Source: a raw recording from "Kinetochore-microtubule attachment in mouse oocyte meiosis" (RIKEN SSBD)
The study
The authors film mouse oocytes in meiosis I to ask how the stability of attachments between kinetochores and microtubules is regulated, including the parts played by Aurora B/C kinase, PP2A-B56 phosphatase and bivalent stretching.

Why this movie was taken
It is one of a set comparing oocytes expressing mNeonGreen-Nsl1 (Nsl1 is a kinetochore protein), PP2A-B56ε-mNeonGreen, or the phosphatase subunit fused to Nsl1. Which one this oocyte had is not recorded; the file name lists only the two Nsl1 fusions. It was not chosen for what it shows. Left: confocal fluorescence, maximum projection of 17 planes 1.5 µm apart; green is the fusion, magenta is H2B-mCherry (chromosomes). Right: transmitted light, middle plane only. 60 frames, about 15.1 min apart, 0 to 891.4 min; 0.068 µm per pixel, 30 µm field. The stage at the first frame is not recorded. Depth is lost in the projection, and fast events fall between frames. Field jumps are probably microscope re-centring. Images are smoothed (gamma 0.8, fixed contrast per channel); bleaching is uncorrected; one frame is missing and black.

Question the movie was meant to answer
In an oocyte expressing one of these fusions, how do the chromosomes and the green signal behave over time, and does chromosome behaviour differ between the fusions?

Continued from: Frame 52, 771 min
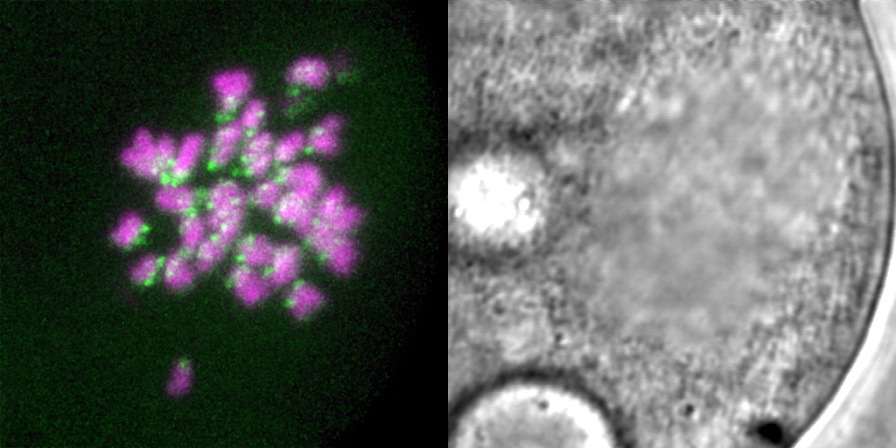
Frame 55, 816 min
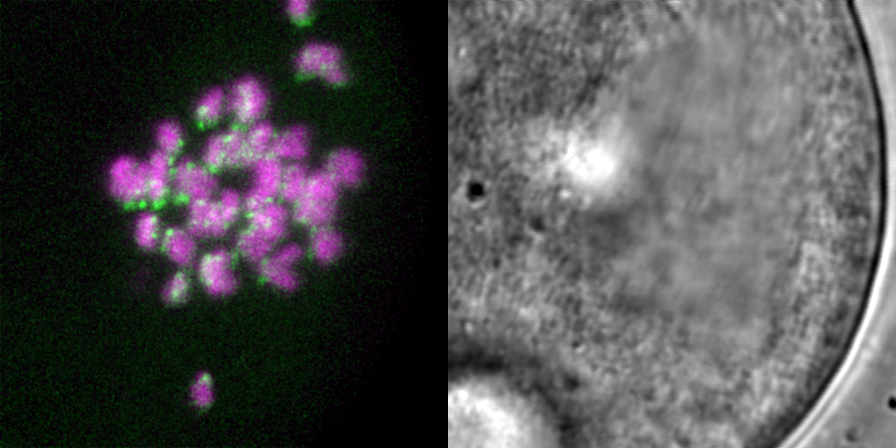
The oocyte is still in meiosis II, with no anaphase and no settled plate, and its dyads keep reshuffling. Small chromatin-free gaps open and shift within the set from 786 to 816 min, while the main set stays about 15-17 µm across. A dyad at its lower left seems to have moved about 3 µm outward by 786 min and returned by 816 min. Such movements suggest that at least some attachments remain labile, although spindle tilting could contribute.

Unaligned chromosomes persist on opposite sides. The small distant one disappeared at 786 min and returned, probably crossing the imaged depth, and another entered at the far edge by 816 min. Their fusion foci mostly face the main set, which fits kinetochores drawn toward the spindle interior with arms trailing behind, by lateral contacts or by microtubules from the far pole.

Many kinetochores in the set also face inward; some form a row along one dyad cluster. The organelle-poor zone persists. The fusion's haze fell again together with transmitted light, so the fusion's identity remains unresolved.

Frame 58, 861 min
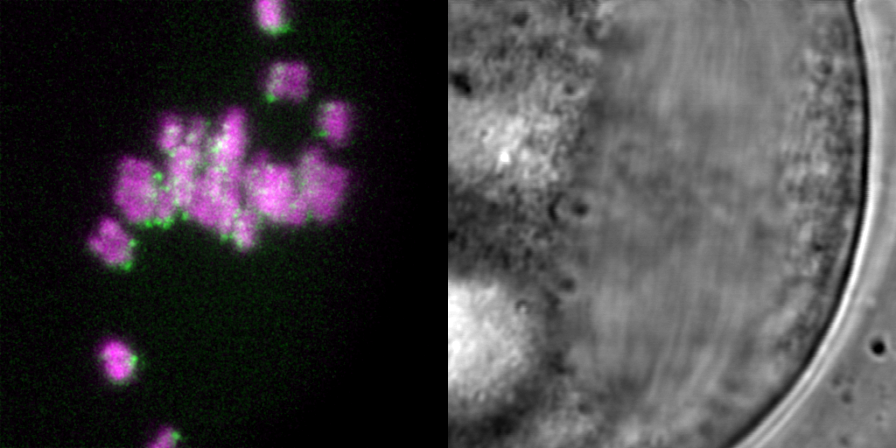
The oocyte has probably swung its second spindle back toward side view, with its dyads in an irregular edge-on plate. At 831 min the set was already narrowing, and it now forms a band about 16 µm long, roughly 5 µm thick on one side but up to 9 µm on the other. Streaks in the organelle-poor zone, probably microtubule bundles, now run across the band. This favours rotation over widespread scattering, though real re-congression may contribute.

Six unaligned chromosomes remain, three on each side. One near the main set was dim and out of focus at 816 min, sharp by 831 min, and lies farther toward its side by 861 min. It may have drifted along the spindle or into the imaged depth, so escape from the plate is not established. The outliers' fusion foci mostly face the spindle interior or plate. Because the streaks extend past several of them, lateral or far-pole attachments are more likely than a pole lying between them and the plate.

No anaphase groups have formed, and the fusion still marks kinetochores without revealing its identity.

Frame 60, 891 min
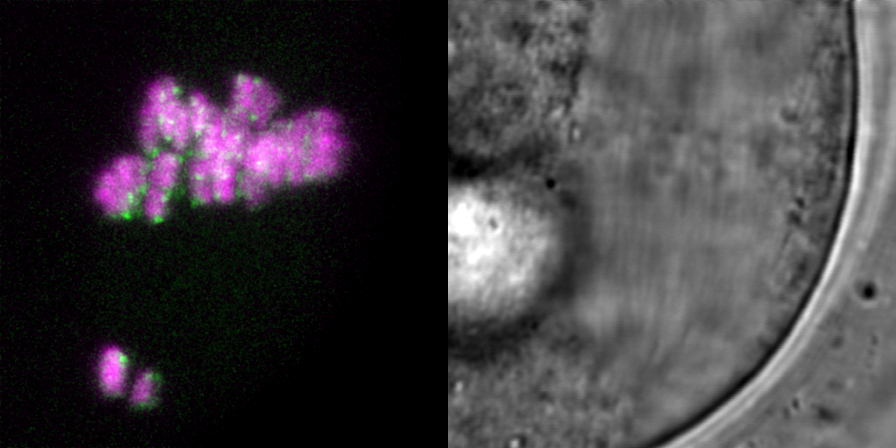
The oocyte is re-gathering its metaphase II dyads into a tighter plate, but it ends the movie misaligned and without anaphase II. The set was loose at 876 min. By 891 min its right end had compacted, and it spans about 17 µm. Several dyads lie parallel to the streaks crossing it, as if sister kinetochores were pulled oppositely.

Three nearby outliers now touch or overlap the plate, so some probably congressed; a slight tilt could mimic this. The farthest on that side left the field.

The two distant outliers on the other side converged from about 6 to 2.5 µm apart, near the edge of the organelle-poor zone. They may be gathering near a pole.

The roughly 10 h without anaphase since meiosis I fits normal cytostatic-factor arrest. The plate is dense for its length and still carries about as much H2B-mCherry signal as the whole complement before anaphase I, so the oocyte probably ends with both anaphase groups on one spindle. Neither early anaphase I nor midzone signal identifies the fusion, and one oocyte cannot show its effect.

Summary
The oocyte must attach homologous kinetochores to opposite poles in meiosis I, then sister kinetochores in meiosis II. Aurora B/C releases wrong attachments, and PP2A-B56 stabilises them. The oocyte broke down its germinal vesicle by 15 min, when the fusion briefly coated all chromatin; it then left the arms and concentrated at kinetochores. Bivalents individualised by 60 min and formed a prometaphase belt by 76 min, kinetochores mostly inward. They kept reshuffling until about 227 min, then stretched and formed a loose plate by 257 min. Homologues separated by 287 min, with probable laggards, while the fusion gathered at the midzone. The retained chromosomes compacted by 332 min and loosened from 363 min, without a nucleus re-forming in sampled frames. About 20 dyads formed a rosette by 529 min. From 499-514 min onward, further chromosomes appeared beside them, and by 680 min the array held about twice the chromatin: the other anaphase group had probably rejoined the oocyte. A plate at 604 min left several chromosomes unaligned; its later broadening and narrowing probably combined this addition, spindle rotation and some real reshuffling. The movie ends at 891 min in meiosis II, misaligned and without anaphase, which fits cytostatic-factor arrest.

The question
Partly. The frames clearly show chromosome and fusion behaviour in one oocyte, but its construct is unrecorded. Kinetochores carry the fusion through both prometaphases (121, 408, 680 min), dimming at meiotic exit. Bivalents stayed labile for hours (76-227 min), so early attachments were not obviously locked. Anaphase I came about 4.5 h after envelope breakdown, from a staggered plate (272-287 min), against 7-9 h in other work (PMC6168559). Three other oocytes from the same day, also of unrecorded construct, took about 4.5, 5.3 and 6.5 h. The slowest aligned many bivalents along one axis about 2.5-3 h after breakdown, earlier than this one, and showed no clumps in its midzone at anaphase; the other two formed midzone clumps like this oocyte. Two behaviours may therefore exist in the set, but which fusion gives which cannot be told. Early anaphase and midzone signal do not identify this fusion; microtubules and attachment stability were not measured.

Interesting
1. The retained set appears to have doubled: about 20 bodies and 70 kinetochore foci at 529 min became more than 30 and about 130 by 680 min, with total H2B-mCherry also roughly doubling. The polar body probably failed to seal or was taken back after the midbody remnant and the cleft lines beside it faded (468-529 min), putting both anaphase groups on one spindle. The doubling is fairly sure; the route is a guess, since the cleft was never seen opening. Late arrival and crowding could explain unaligned chromosomes without poor error correction. Test with a membrane label, wider field, three-dimensional kinetochore counts and chromosome spreads.

2. The fusion marked the midzone (287-302 min) and a probable midbody remnant (408 min). PP2A-B56 might act there, or overexpressed protein might accumulate and perhaps disturb cytokinesis. Location is moderately sure; function is unknown. Compare constructs of known identity and a phosphatase-dead version, with labelled tubulin and a midbody marker, scoring polar-body retention.

3. Kinetochore foci nearly vanished at 317-332 min, then returned by 378 min. Kinetochores may partly disassemble between divisions as Cdk1 dips. Moderately sure, because compaction hides foci. Test by three-dimensional quantification against a centromere marker, photoconversion to separate old from new protein, and Cdk1 manipulation.

